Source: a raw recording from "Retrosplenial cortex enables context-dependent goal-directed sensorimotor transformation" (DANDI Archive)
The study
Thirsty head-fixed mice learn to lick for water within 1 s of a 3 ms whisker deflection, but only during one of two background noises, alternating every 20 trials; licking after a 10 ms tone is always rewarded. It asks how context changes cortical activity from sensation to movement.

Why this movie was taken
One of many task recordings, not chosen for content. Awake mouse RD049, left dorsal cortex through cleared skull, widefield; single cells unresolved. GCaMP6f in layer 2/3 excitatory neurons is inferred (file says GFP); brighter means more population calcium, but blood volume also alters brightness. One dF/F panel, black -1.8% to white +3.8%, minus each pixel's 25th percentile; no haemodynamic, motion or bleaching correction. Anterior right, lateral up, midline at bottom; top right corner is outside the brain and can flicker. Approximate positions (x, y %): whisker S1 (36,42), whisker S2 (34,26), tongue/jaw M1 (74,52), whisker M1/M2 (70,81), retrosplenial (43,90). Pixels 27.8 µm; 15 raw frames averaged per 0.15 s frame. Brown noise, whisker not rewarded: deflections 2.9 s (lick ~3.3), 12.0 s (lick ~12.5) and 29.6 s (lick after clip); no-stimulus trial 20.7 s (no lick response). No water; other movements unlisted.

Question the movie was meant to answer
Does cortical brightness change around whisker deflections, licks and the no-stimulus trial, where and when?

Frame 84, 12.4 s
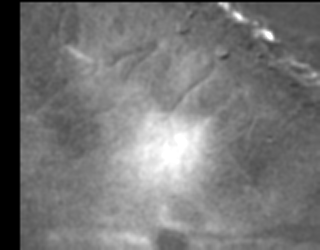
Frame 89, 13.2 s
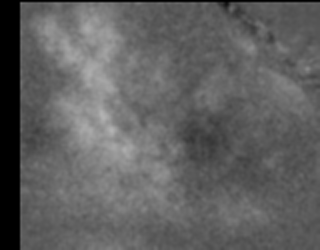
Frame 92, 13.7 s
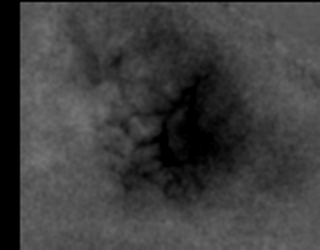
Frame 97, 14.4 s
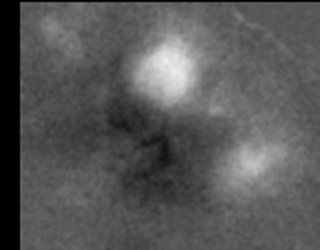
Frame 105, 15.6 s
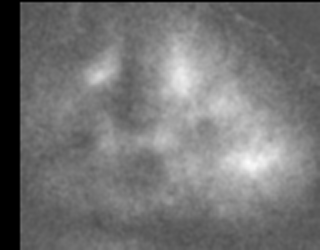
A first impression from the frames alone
The face network stays quiet during the false-alarm lick but bursts strongly when no lick is listed. At 12.4-12.8 s, spanning the lick at about 12.5 s, central limb/trunk cortex is very bright while frontal and tongue/jaw cortex is at or below its surroundings. The frontal area was already dark at 11.8 s. At 3.3 s tongue/jaw M1 also rises little. The same frontal and orofacial areas later become very bright at 14.4, 15.5, 22.1 and 24.1 s with no listed lick. If those bursts are mouth movements, layer 2/3 face-motor activity is inverted relative to listed licking. Possible explanations are unlisted licks or chewing, drive from deeper layers or the other hemisphere, or an unrewarded lick that recruits this network weakly.

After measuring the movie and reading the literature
Face cortex bursts are not tied to licks
In one mouse, mouth-related cortex brightens more at unlabelled moments than at two unrewarded licks, but it is not reversed at those licks, two similar bursts fall where the task forbids licking, and another mouse shows equally weak changes at rewarded licks; what the mouth was doing is unknown.

What cannot be tested comes first: there is no lick, jaw or tongue trace and no blood correction, so nothing here shows what the mouth was doing.

What is seen. At the 12.5 s false-alarm lick, central limb/trunk cortex reaches +3.6% while tongue/jaw M1 is +0.8% and anterolateral motor cortex about +0.2%. Face and frontal areas later reach 2-3.7% in 4 of 4 named bursts. Moving regions by 8% of the frame does not remove the contrast.

What is corrected. Frontal cortex was dark before the whisker stimulus. Face-frontal change is weak but positive at peak in 2 of 2 licks (+0.54, +0.47) and inverted in 0 of 2; the face-minus-central contrasts sit at the 12th and 6th percentiles of non-lick times, low but not exceptional. The 22 s burst becomes a central, edge-flash event. The 14.4 s burst climbs out of a vessel-shaped trough.

Do bursts need licking? A map template built from the four bursts finds the pattern in 2 of 4 no-lick windows of this movie, about 1.7 s and 0.9 s before deflections. The Methods require 2-5 s without licking before a trial, so those two are very probably free of detected licks. The four named bursts are outside guaranteed windows, and licks there remain possible.

What goes against this reading. In the same mouse's other session only 1 of 3 windows has a marginal hit, and two look-alikes chosen by eye fail the template. RD054 and RD056 give 0 of 6 windows. RD039 gives 3 of 3 but with obvious vessel signal. One hit in the main movie is blood rebound. The GFP control gives 0 hits in 4 windows yet comes close (correlation 0.80, amplitude 0.29 against 0.30), and its raw swings reach 2%.

Is weak recruitment special to unrewarded licks? Not shown. Responses are strong in 2 of 2 rewarded licks in RD056, weak in 3 of 3 in RD039, and moderate at one unrewarded lick in RD054. The burst pattern occurs at 0 of 8 listed licks in GCaMP mice, rewarded or not, so its absence at false alarms is not distinctive.

Relation to print. The source paper (opened) reports averaged orofacial and ALM-tjM1 correlations in no-lick windows. Jaw-movement responses of tjM1 neurons before licking and lower early ALM lick-direction activity in false alarms are also published. Only the single-event comparison is new, and two licks in a 30 s excerpt could be chance.

Verdict. A real contrast within one movie, best read as two different events; inversion is not supported and mechanism is untested.

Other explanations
1. Unlisted licks, chewing or grooming drive at least one of the four named bursts (about 50%; compatible with the best explanation). For: only each trial's first lick is listed and all four bursts are outside the guaranteed windows. Against as a full account: 2 look-alikes inside no-lick windows.

2. Blood and baseline effects inflate the contrast (about 45% as a contributor, 10% as the whole). For: dips below -1.5% follow 2 of 2 licks within about 1-2 s; the 14.4 s burst starts from one; a template hit at 6.0 s is a rebound; no reflectance correction; GFP face-cortex rises reach 2.0% and GFP map correlation reaches 0.80. Against: the dip starts about 13.35 s, after the 12.5 s lick frames; RD049 global-regressed face peak 1.46 and 0.3 s step 2.28 exceed GFP 1.03 and 1.34. One GFP movie only.

3. Movement artefact distorts the lick frames (25% as a contributor). For: edge and midline flashes. Against: broad central brightness outlasts the early flash phase only partly; this is not decisive.

4. Weak recruitment of superficial face-motor cortex specific to unrewarded licks (about 12%). For: 2 of 2 licks in RD049; strong in 2 of 2 rewarded licks in RD056. Against: weak in 3 of 3 rewarded licks in RD039; moderate in RD054's unrewarded lick; no rewarded lick in RD049 was seen, and mouse, motion and baseline differ.

5. Whisker-evoked orofacial suppression as in PMC8285666 (about 10%). Against: frontal darkness precedes the stimulus and ALM does not fall further.

6. True inversion with licking (about 3%). Against: 0 of 2 licks inverted.

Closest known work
Nearest: PMC13313688 (opened, source). Same mice and task; averaged ALM-tjM1 and orofacial correlations in the no-lick window. Left as new: only a single-event comparison with two false-alarm licks in one session.

PMC8285666 (opened, passages): widefield and spikes; brief tjS1/tjM1 reduction after the whisker stimulus, then widespread movement-related activity including limb/trunk. Differs: delayed task, hit trials. Its tdTomato controls show positive midline/frontal intrinsic signals.

PMC6859494 (opened, passages): tjM1 neurons encode lick direction and respond during small jaw movements before licking. Cellular, not widefield.

PMC13346651 (opened, passages): ALM at 30 ms is higher in the lick direction only for correct trials; at 0.2-0.4 s lick-related separation is largest in ALM. Spikes, early window.

PMC7332290 (opened, passages): widefield GCaMP by outcome, including false-alarm videos (not viewed); frontal and lateral motor activation in rewarded trials and correlation with body movement.

PMC12119086 (not opened, abstract only): haemodynamic occlusion measured with GFP.

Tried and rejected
- A whole-image frame-difference motion index was mostly noise (median 0.082, maximum 0.100 in the main movie); bone-edge brightness was used instead.
- ROI centres from the mean burst map merged the two foci (its 'frontal' peak at 66,39 is face S1); atlas ROIs with jitter were used.
- By-eye repeats at 2.55 and 10.05 s in the second RD049 session were dropped as evidence because the template test did not detect them.
- Display saturation and ROI placement were rejected as causes.
- Raw amplitude as proof of calcium was rejected: GFP swings reach about 2%.
- RD039 depends on the measure: face change is +0.71, +0.67, +0.02 at peak but -0.63, -0.60, -0.85 with a three-frame mean.
- One script stopped on an empty window and was rerun.
- Could processing have produced it? The per-pixel 25th-percentile baseline shifts levels, not changes, and averaging 15 frames (0.15 s) can blunt a very brief response but not one lasting several frames. One-photon projection mixes depth and neuropil. The 30 s excerpt holds only two listed licks, so chance selection is a real possibility.

